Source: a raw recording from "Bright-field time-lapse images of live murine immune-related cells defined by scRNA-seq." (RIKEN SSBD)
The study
Single live mouse cells were filmed in bright field, then isolated by an automated cell picker and profiled by single-cell RNA sequencing, which gave each cell its type. One set covers three cell lines (T cell, leukemia, hematopoietic progenitor); the other covers primary peripheral blood mononuclear cells (CD4+ T, CD8+ T and B cells).

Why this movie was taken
It is one of many recordings in a collection pairing live, label-free movies with sequencing-defined cell types; it was not chosen for a particular event. It shows one primary blood cell, later typed as a B cell. No treatment, stimulus or control is recorded; medium, temperature and substrate are unknown. Imaging: Nikon Ti2-E, 20x objective, greyscale transmitted light, one focal plane, 30 frames, 1 min apart (0 to 29 min). Brightness is optical contrast and depends on focus; there is no reporter. The single panel is a 32 x 32 µm crop, enlarged 4x from 100 x 100 px (0.08 µm per pixel as shown), with fixed contrast and no frame averaging. The crop appears to be re-centred on the cell in each frame (inferred), so travel across the dish cannot be read, and background objects may shift.

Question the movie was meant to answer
What do the outline, size, internal texture and optical contrast of this cell look like over 29 min, and do any of them change?

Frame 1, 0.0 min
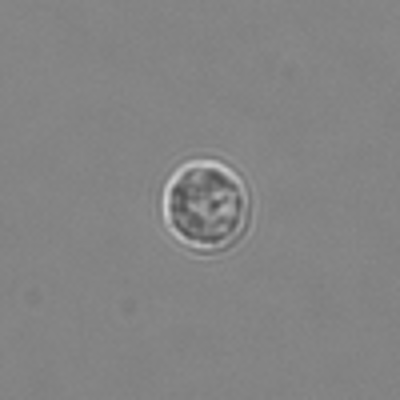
This is a single mouse B cell from blood, and it looks like a small, intact, resting-type lymphocyte: nearly circular, about 6.5 to 7 µm across, with no uropod, leading lamella or blebs. In resting B cells generally, a compact nucleus full of condensed chromatin occupies most of the volume, wrapped in a thin cytoplasm with a few mitochondria. Beneath the membrane, a cortex of actin, myosin and ERM proteins provides the tension that rounds the cell, while microvilli too fine to resolve here store spare membrane. Such a cell circulates until chemokine or antigen-receptor signals make it polarise, crawl or spread.

The smooth, continuous rim fits an intact membrane under even cortical tension, and the lack of spreading suggests little adhesion to the substrate. The interior's coarse dark and light patches probably combine heterochromatin blocks with overlying organelles; without a nuclear label I cannot draw the nuclear boundary. The rim brightness and outer rings are diffraction, so they depend on focus as well as on the cell's refractive index.

With no stimulus recorded, the next 29 minutes test whether this cell holds its shape, volume and internal arrangement, or polarises, swells or deteriorates. A single frame cannot prove viability; continued internal motion would support it.

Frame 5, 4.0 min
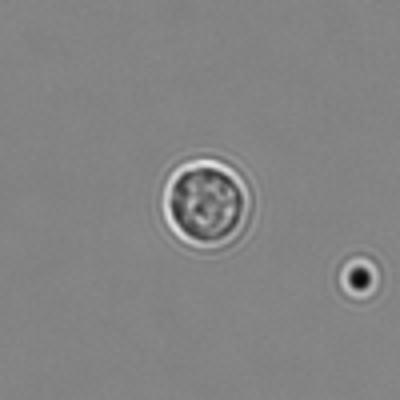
The B cell briefly polarised and then rounded up again, so the calm sphere at 0 min was one phase of an active cycle, not a settled resting shape as I first implied. By 1 min it had pushed out a blunt knob on a broad neck. At 2-3 min the opposite side became a thinner, lower-contrast, irregular margin, and the knob's axis had swung round. By 4 min both ends were gone.

This resembles amoeboid polarity, with the knob probably a uropod and the thin margin a leading edge. In migrating lymphocytes, Rac-driven actin assembly extends the front while RhoA and myosin II contract the rear. Two faint particles shifted together by nearly 8 µm toward the knob side in the first minute, and one of them by a further 8-9 µm in the next. If they were stationary, the cell crawled with the knob trailing; if medium carried them past, the knob could instead be a pressure-driven bleb on a cell going nowhere. As the cell rounded, between 3 and 4 min, a denser particle shifted by under 2 µm.

Recovery within a minute, at nearly the original diameter, suggests the cortex regained even tension without lasting swelling or shrinkage. It also argues against apoptotic blebbing. The internal patches rearranged, perhaps as the nucleus and organelles turned with the cell. What triggered polarisation is unknown.

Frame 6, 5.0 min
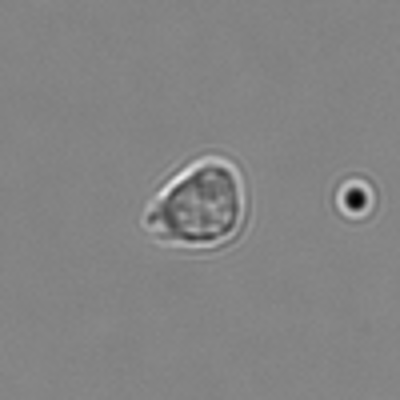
The B cell has polarised again within a minute, so the sphere at 4 min was a pause between shape changes. It is now a teardrop about 8 µm long, tapering from a broad, smooth body to a single narrow tip.

The rounded compartment filling the body is probably mostly nucleus, too bulky and stiff to enter the taper, while cytoplasm collects in the paler tip around a small dark granule, perhaps a mitochondrion or vesicle. In crawling lymphocytes, the uropod holds much of the cytoplasm and many organelles behind the nucleus, so a uropod is one reading. Nearly straight flanks suggest a cortex under tension, pulled by rear actomyosin contraction or by a tip stuck to the substrate. They fit a free pressure-driven bleb less well.

The dense particle shifted about 6.5 µm relative to the cell, nearly at right angles to the tip's axis. That gives no support to the tip as a trailing rear, so it could equally be a side protrusion. There is no clear thin leading margin opposite it, and polarity and crawling remain unproven. Repeated reshaping without obvious volume change supports a live cell with active actomyosin.

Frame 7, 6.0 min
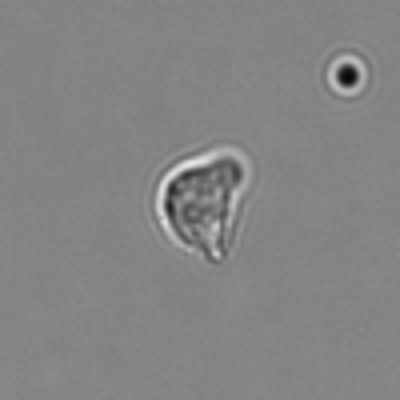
The B cell has gone from one tapered tip to two projections within a minute, so no single front-rear axis has settled. It now spans roughly 9 µm, with a blunt lobe at one corner, a narrow tip at the other end, and a nearly straight flank between them. The opposite flank still bulges smoothly, probably around the nucleus.

The tip now points about a quarter turn from the earlier one: either the cell turned or it retracted one tip and made another. The straight flank suggests cortex drawn taut between the two projections. The lobe could be an actin-driven protrusion, a bleb or a contracted rear. The tip's inverted contrast suggests it is thin or lies at another height, perhaps touching the substrate.

The rounded inner compartment is no longer distinct, perhaps because the nucleus deformed or tilted. The nearby particle shifted about 10 µm relative to the cell, toward the lobe's side and away from the tip. If it was stationary, the thin tip lay on the leading side and the lobe trailed, which further weakens the uropod reading of a tip at 5 min. Either could have moved, so crawling remains unproven.

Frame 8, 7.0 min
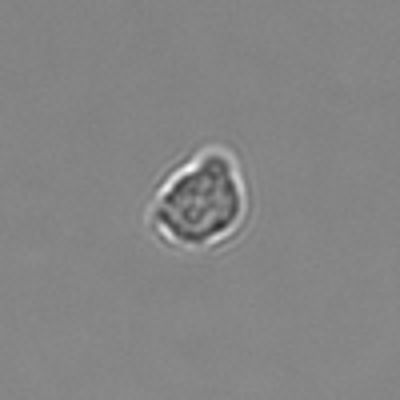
The B cell has withdrawn its long tip and become more compact within a minute, but it has kept its blunt lobe, so the two projections behave independently. The body is now about 7 µm across, with the former tip region smoothly rounded. A short, pale point has appeared on another flank, interrupting the dark margin there.

The lobe and the point differ from their earlier positions by turns in opposite directions, and a small ring-like structure has stayed in the body, probably a vesicle or organelle. Simple rotation therefore explains this poorly; retraction of one tip and growth of another fits better. Myosin II contraction or release of an adhesion could have pulled the tip in, while local actin assembly or a weak cortical spot could have made the new point.

The lobe is narrower and holds a granule-like feature. That suggests cytoplasm has filled it, and fits a newly inflated, organelle-poor bleb less well, though a refilled bleb remains possible. No stable front-rear axis has formed.

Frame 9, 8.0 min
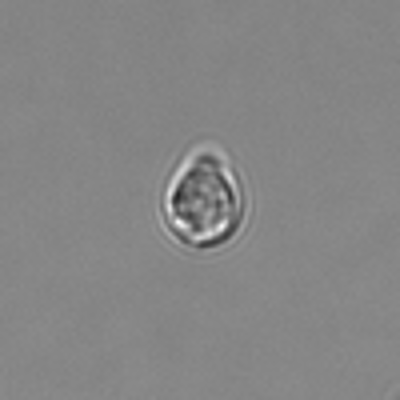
The B cell has resolved its two projections into one axis: it withdrew the side point within a minute and kept the lobe, which now merges into a tapered end. The cell is egg-shaped, about 8 by 6 µm. With the lobe holding nearly the same bearing for two frames, this is the first hint of persistent polarity, although one minute is too short to call it stable.

At the broad pole opposite the lobe, the margin has changed from a dark rim to a bright inner band with a dark outer arc. This could be a thin, actin-rich cytoplasmic front ahead of the nucleus, with the lobe as a uropod drawn in by myosin II. However, the reversed contrast could equally mean that the cell tilted and this pole lies at another height. Its smooth curve shows no ruffles to favour a front.

The ring-like structure is no longer distinct, probably displaced or out of focus. The narrower outline need not mean volume loss, since cell height is unknown.

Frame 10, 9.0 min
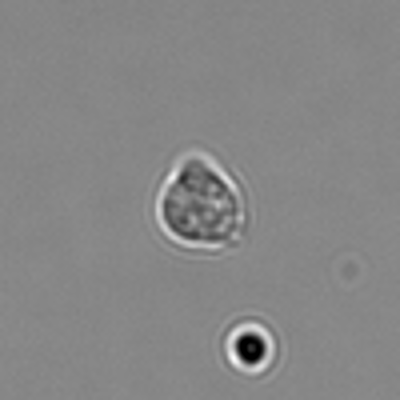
The B cell has kept its tapered end for a third frame, at nearly the same bearing, so its polarity now looks more persistent than the earlier minute-by-minute switching. The body has broadened to about 7 µm, while the taper has become a shorter, blunter shoulder filled with textured cytoplasm. This fits a uropod-like rear better than an empty bleb.

Roughly opposite the taper, the smooth rim gives way to a ragged, low-contrast corner with small granules, recalling the thin margin at 2-3 min. It could be a small actin-driven front, although a few tiny blebs or a folded edge would look similar. The band I tentatively called a front at 8 min has vanished, so tilt or height probably explains it better.

A dense particle has entered the view on the ragged side. The cell may have advanced toward it, but particle drift is equally possible, so crawling remains unproven.

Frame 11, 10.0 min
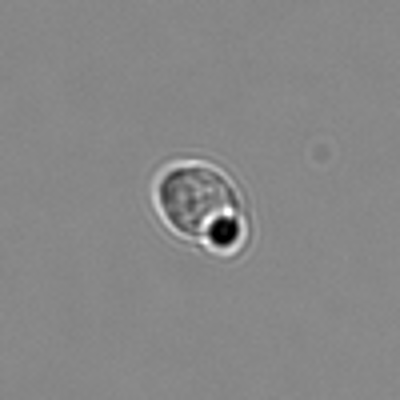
The B cell has met the dense particle that was clear of it at 9 min, and its taper has rounded off, leaving an oval body. The particle and a second, faint one beyond it shifted equally, by about 9.5 µm relative to the cell, which rules out independent drift of the two. Either the cell crawled past two stationary objects, or the medium carried both past the cell.

The crawling path would point almost directly away from the former taper, so that end would be a uropod, drawn in by myosin II contraction. The pace would be ordinary for an amoeboid lymphocyte: polarised naive T cells on ICAM-1 with CCL21 reach 15-30 µm per minute (PMC8024898). However, in sister recordings small particles pass B cells that stay round at similar speeds and in the same direction. The match of path and shape is therefore suggestive, and crawling stays unproven.

The particle now overlaps the cell's margin, near where the ragged corner was. Its halo merges with the rim, so I cannot tell membrane contact from overlap at another height, and nothing shows binding or uptake. The contact could be chance.

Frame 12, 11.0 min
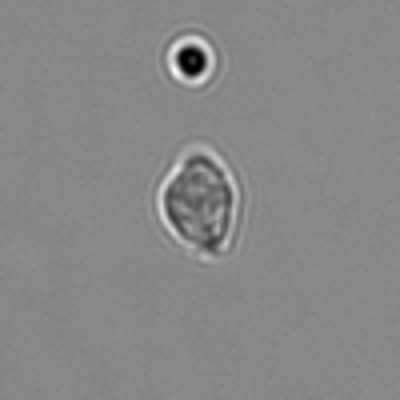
The B cell has parted from the dense particle, so their overlap at 10 min led to neither lasting attachment nor uptake. What is probably the same particle now lies about 11.5 µm from the cell's centre, with a clear gap between them.

The cell has lengthened again, to roughly 8.5 by 6 µm. The end facing the particle is a smooth dome set off by a slight shoulder, and the opposite end is a ragged, low-contrast margin around a dark granule. If the particle stayed put, the cell moved about 14 µm with the ragged end leading. The ragged end would then be the actin-driven front and the dome a uropod drawn in by myosin II.

That pace is within reach of polarised naive T cells, but particles pass round, non-protruding B cells in the same direction in sister recordings, so flow may have supplied some or all of the shift. The faint second particle has left view, removing the check I used at 10 min. The shape fits crawling in that direction without proving it.

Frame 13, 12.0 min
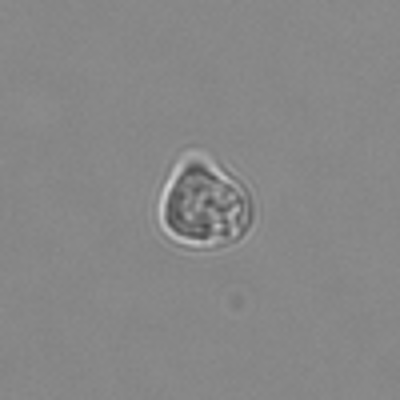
The B cell has kept its tapered end while rebuilding the opposite side, so its rear looks more stable than its front. The smooth dome facing the dense particle at 11 min is still at nearly the same bearing, now a blunter cone. The ragged point has given way to a broad, rounded lobe, swung toward one flank and filled with fine granules. The cell is now an asymmetric teardrop about 7.5 µm across.

If the cone is a uropod held by myosin II, the lobe could be a widened actin-driven front that is steering. The nearly straight flank between them fits cortex under tension. However, lymphocyte lamellae usually exclude organelles, so the granules may instead be membrane folds or small ruffles, or cytoplasm pushed into a bleb.

The dense particle has left view. If it stayed put, the cell probably moved away again with the lobed side leading, but drift could also have removed it. A faint particle has appeared on the lobed side; whether it is the earlier one is unclear.

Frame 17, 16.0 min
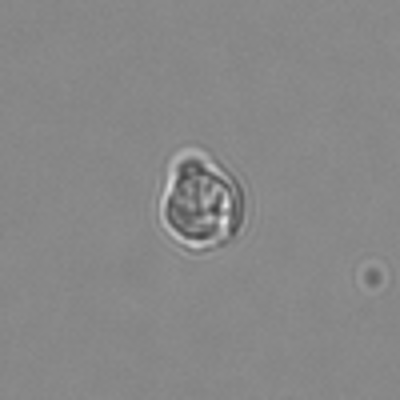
The B cell lost its polarity, built a protrusion to one side, and then returned to nearly its old axis within four minutes. The cone was gone by 13 min, leaving a nearly round, 7 µm body with a small flap. By 14 min the cell had pushed out a ragged, granular projection, stretching to almost 9 µm, with a smooth side opposite. At 15 min a knob stood on a broad neck opposite a ragged margin, roughly a quarter turn from the 14 min axis but close to the bearing of the 12 min cone.

The recurring pairing of smooth end and ragged end suggests an actomyosin-contracted rear and an unstable actin-driven front. The knob's return could mean that the old rear kept some cortical bias through rounding, or that a steady outside influence such as adhesion or flow re-imposed it; chance is also possible.

From 15 to 16 min the knob held its bearing while the ragged margin smoothed and a clear crescent appeared on one flank. It could be a thin lamella or a bleb lifted off the old cortex; tilt could look similar. Passing particles were too intermittent to measure travel.

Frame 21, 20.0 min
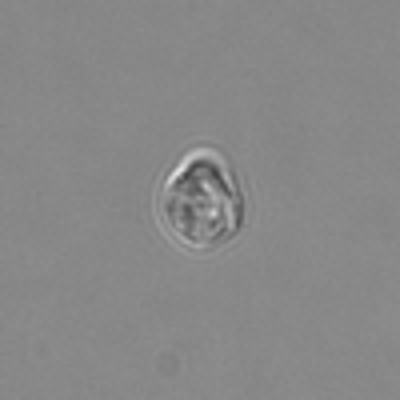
The B cell has kept its blunt end on one side for about five minutes, its longest run so far, while rebuilding the opposite end almost every minute, which agrees with my 12 min view that the rear is the steadier end. The axis still swung to and fro, by up to about an eighth of a turn, and the blunt end pulsed in shape: a pronounced knob on a neck at 18 min, drawn in by 19 min, and a short cone now. The other end went from smooth to a point, a ragged margin, a granular tuft, then a smooth, low-contrast edge.

From 16 to 18 min, probably the same particle shifted about 10 µm per minute toward the knob side. If it was stationary, the cell crawled with its irregular end leading, making the knob a likely uropod squeezed by myosin II. Flow could give the same shift, and could also bend a soft knob downstream. The tuft could be actin-rich ruffles or tiny blebs, and was gone within a minute. The flank crescent vanished by 17 min and a similar one is present now, so it is probably a transient fold, lamella or tilt effect.

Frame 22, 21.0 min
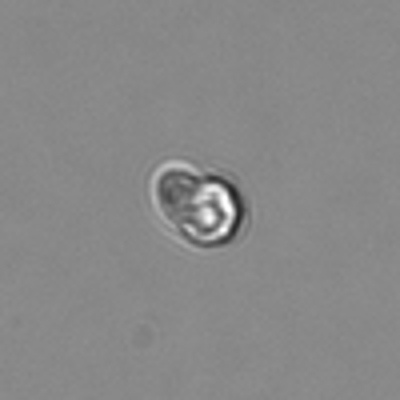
The B cell has pinched into two unequal compartments within a minute, and its polarity axis has swung by roughly an eighth of a turn. The short cone has become a broad lobe, set off from a rounder body by a notch on one flank while the other flank stays smooth. The cell is now about 8.5 µm long. The body probably holds most of the nucleus and the lobe displaced cytoplasm, since the lobe looks granular rather than empty. Their opposite contrast suggests they lie at different heights.

The faint particle, and apparently a second fainter one, both shifted about 3 µm toward the lobe side. If they are stationary, the cell crawled with the smooth body leading and the lobe trailing, supporting a uropod squeezed by myosin II. Common flow is not excluded. The pace is slower than my earlier estimates, perhaps a pause while the cell turned.

The one-sided, abrupt notch fits shape change better than division. The flank crescent is no longer distinct.

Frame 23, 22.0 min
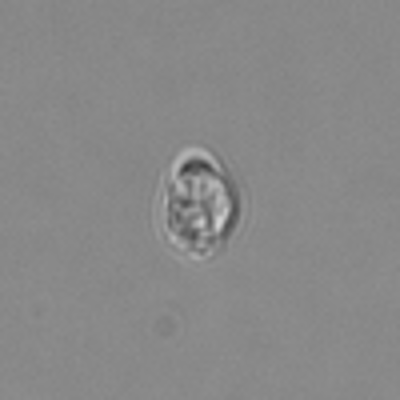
The B cell has erased its two-compartment pinch within a minute and returned to a single axis, about 8 by 6 µm, with a smooth dome at one end and a ragged, granular margin opposite. The loss of the notch further supports shape change over division. The dome lies roughly an eighth of a turn or a little more from the former lobe, so the lobe either swung round with the cell or was drawn in while a new pole formed. The dome is probably the contracted, myosin II-rich rear and the ragged end an unstable actin-driven front, as in earlier pairings.

The ring inside the body has given way to finer patches, perhaps because the nucleus and organelles rearranged or tilted out of focus.

Both faint particles shifted equally, by about 2 µm. If they are stationary, the cell is still slow and moved oblique to its new axis, which fits reorientation better than directed crawling; gentle common flow remains possible.

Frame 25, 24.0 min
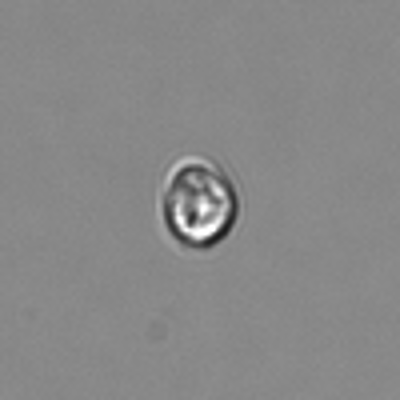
The B cell has stopped extending its ragged end and rounded up, then begun to lengthen again. By 23 min both the dome and the ragged, granular margin were gone, leaving a smooth sphere about 6.5 µm across. By 24 min the cell is an egg of about 7 by 6 µm, with a shallow, clear crescent at roughly the old dome's bearing and a smooth opposite side.

Actin protrusion probably collapsed while cortical actomyosin restored even tension. The whole cell has now taken the reversed contrast that only the body showed at 21 min, with a dark rim around a bright interior. The faint particles look unchanged, so the cell itself probably sits at another height or has become taller, perhaps as it let go of the substrate. Some round B cells in sister recordings show this contrast throughout, so it is no sign of damage. It also means the smaller outline cannot be read as volume loss.

The crescent could reflect polarity memory in the cortex, but the same side of the rim also differed at 0 and 4 min, when the cell was round, so uneven illumination is at least as likely.

Both faint particles shifted about 1.5 µm away and then mostly back, for a net change of about 1 µm, so the cell has almost stalled relative to them. A dark granule now stands out inside, probably a moved or refocused organelle.

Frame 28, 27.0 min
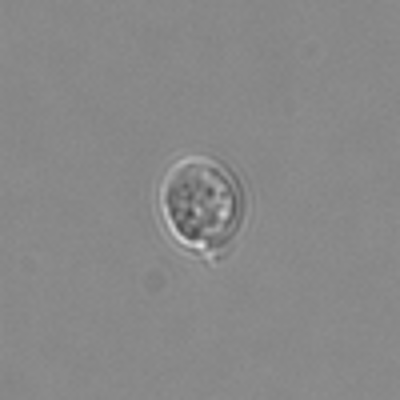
The B cell rounded up once more, then repolarised and put out a thin process. It was a smooth sphere of about 6 µm at 25 min. By 26 min the clear crescent was back at its old bearing, with a ragged patch on the lower flank. By 27 min a thin, beaded process about 1.5 µm long projects from the pole roughly opposite the crescent. The repeated axis could be polarity memory, but a fixed tilt in the illumination would put a crescent there too.

The faint particles shifted together by about 3 µm, mostly returned, then moved roughly 4.5 µm in the last minute, toward the crescent side. If they are stationary, the cell has resumed crawling and the process lies on its leading side, so it may be a thin actin-rich protrusion or a remnant of the ragged front. A retraction fibre would be expected at the rear, but flow could mislead.

The rim stayed dark around a bright interior to 26 min. Now the body has much lower contrast and many fine granules, as expected where a cell passes between reversed and ordinary contrast. The particle's similar appearance argues against a large focus shift, so the cell probably settled or flattened. Early swelling or membrane damage could look similar; regained contrast would argue against damage.

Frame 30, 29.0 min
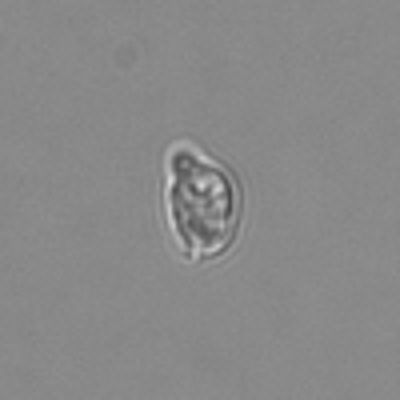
The B cell has rebuilt a knob-and-front axis, with the knob on the side where the strongest uropod candidates formed earlier. By 28 min a granule-filled knob had formed on a broad neck near the former crescent, and it persists now as the cell stretches to roughly 9 by 5 µm. Probably the same faint particle passed toward the knob end, by about 10 and then 8 µm. If it was stationary, the cell crawled with the knob trailing, and myosin II probably squeezed the rear while the opposite end advanced. Particles pass round B cells at this speed in sister recordings, so flow alone could account for the shift.

The end opposite the knob replaced its beaded process with a thin, low-contrast lobe, then a smoother margin with a small cleft, fitting a short-lived actin-driven front. A ring-like compartment, perhaps nucleus, gave way to elongated patches, perhaps as it deformed or tilted.

The rim is bright again, so the cell has probably returned to its earlier height. That and renewed reshaping argue against the damage I raised at 27 min. Over 29 minutes, this cell repeatedly alternated between rounding and polarising, without clear lasting swelling, shrinkage or division; the trigger remains unknown.

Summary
A blood B cell keeps its shape through a balance between cortical actomyosin tension, which rounds it, and local actin assembly or cortical weakening, which lets it protrude. This cell moved repeatedly between those states. It was a 6.5-7 µm sphere at 0 min, polarised at 1-3 min, rounded at 4 min, then made and withdrew short-lived tips at 5-7 min. A tapered end persisted from 7 to 9 min, and smooth-ended, ragged-fronted shapes followed at 11-12 min. Polarity was lost at 13 min, and by 15 min a knob stood again near its old bearing, staying on that side to 20 min. The cell pinched into two compartments at 21 min, rounded at 23 and 25 min, and ended elongated with a knob at 28-29 min. By analogy with other lymphocytes, the blunt end is probably a myosin II-squeezed uropod and the ragged end an actin-driven front. Particles shifted by 6-14 µm per minute past the polarised cell, but similar shifts occur past round B cells in sister recordings, so crawling is possible and unproven.

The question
The movie answers the question partly. Outline clearly changes: round at 0 min, lobed with a side point at 7 min, dome and ragged end at 11 min, two compartments at 21 min, and about 9 by 5 µm with a knob at 29 min. Projected size varies from a roughly 6 µm sphere (25 min) to about 9 µm long, without an obvious lasting trend; the smallest outlines coincide with reversed contrast, and volume is unknown because height was not measured. Internal texture shifts among coarse patches, rings and granules, so the contents rearrange or tilt, but nucleus and organelles cannot be assigned. Contrast reverses: the rim turns dark and the interior bright over the body at 21 min and the whole cell at 23-26 min, passes through a faint stage at 27 min, and is ordinary again at 29 min. The background particles keep their appearance, so the cell probably changed height or thickness, not the focus.

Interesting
1. The cell alternates rounding and polarising with no recorded stimulus, while three other B cells from the collection stay mostly round. Leukaemic B cells in early culture switch between round and irregular forms within 20 s, without added chemokine (PMC3995717), so one-minute frames may miss some cycles. This could be spontaneous cortical excitability, or a response to handling, serum or substrate. The alternation is certain, the cause unknown. Test: film many B cells every few seconds, with and without chemokine, on adhesive and non-adhesive surfaces, adding myosin II or Arp2/3 inhibitors.

2. Knobs re-form on the same side of the cell at 1-3, 15-18 and 28-29 min, even after rounding. This could be polarity memory; in neutrophil-like cells, RhoA and myosin II keep an established rear refractory to reorientation (PMC8595366). A steady outside influence such as flow or adhesion could do the same. Confidence is low. The crescents at 22-26 min add little, because that side of the rim also differs when the cell is round. Test: image labelled myosin, ezrin and F-actin in 3D, and rotate the dish.

3. The large particle shifts all run in nearly one direction, toward the usual knob side, and shrink to about 1-3 µm per minute when the cell is round (3-4 and 22-26 min). Shape may therefore gate motility, as in leukaemic B cells, where polarised cells move faster than round ones (PMC7010256). Alternatively, flow carries particles past an attached cell, and a rounded cell that lifts off drifts along with them. Confidence is low. Test: track uncropped stage positions against fixed beads, in still medium.

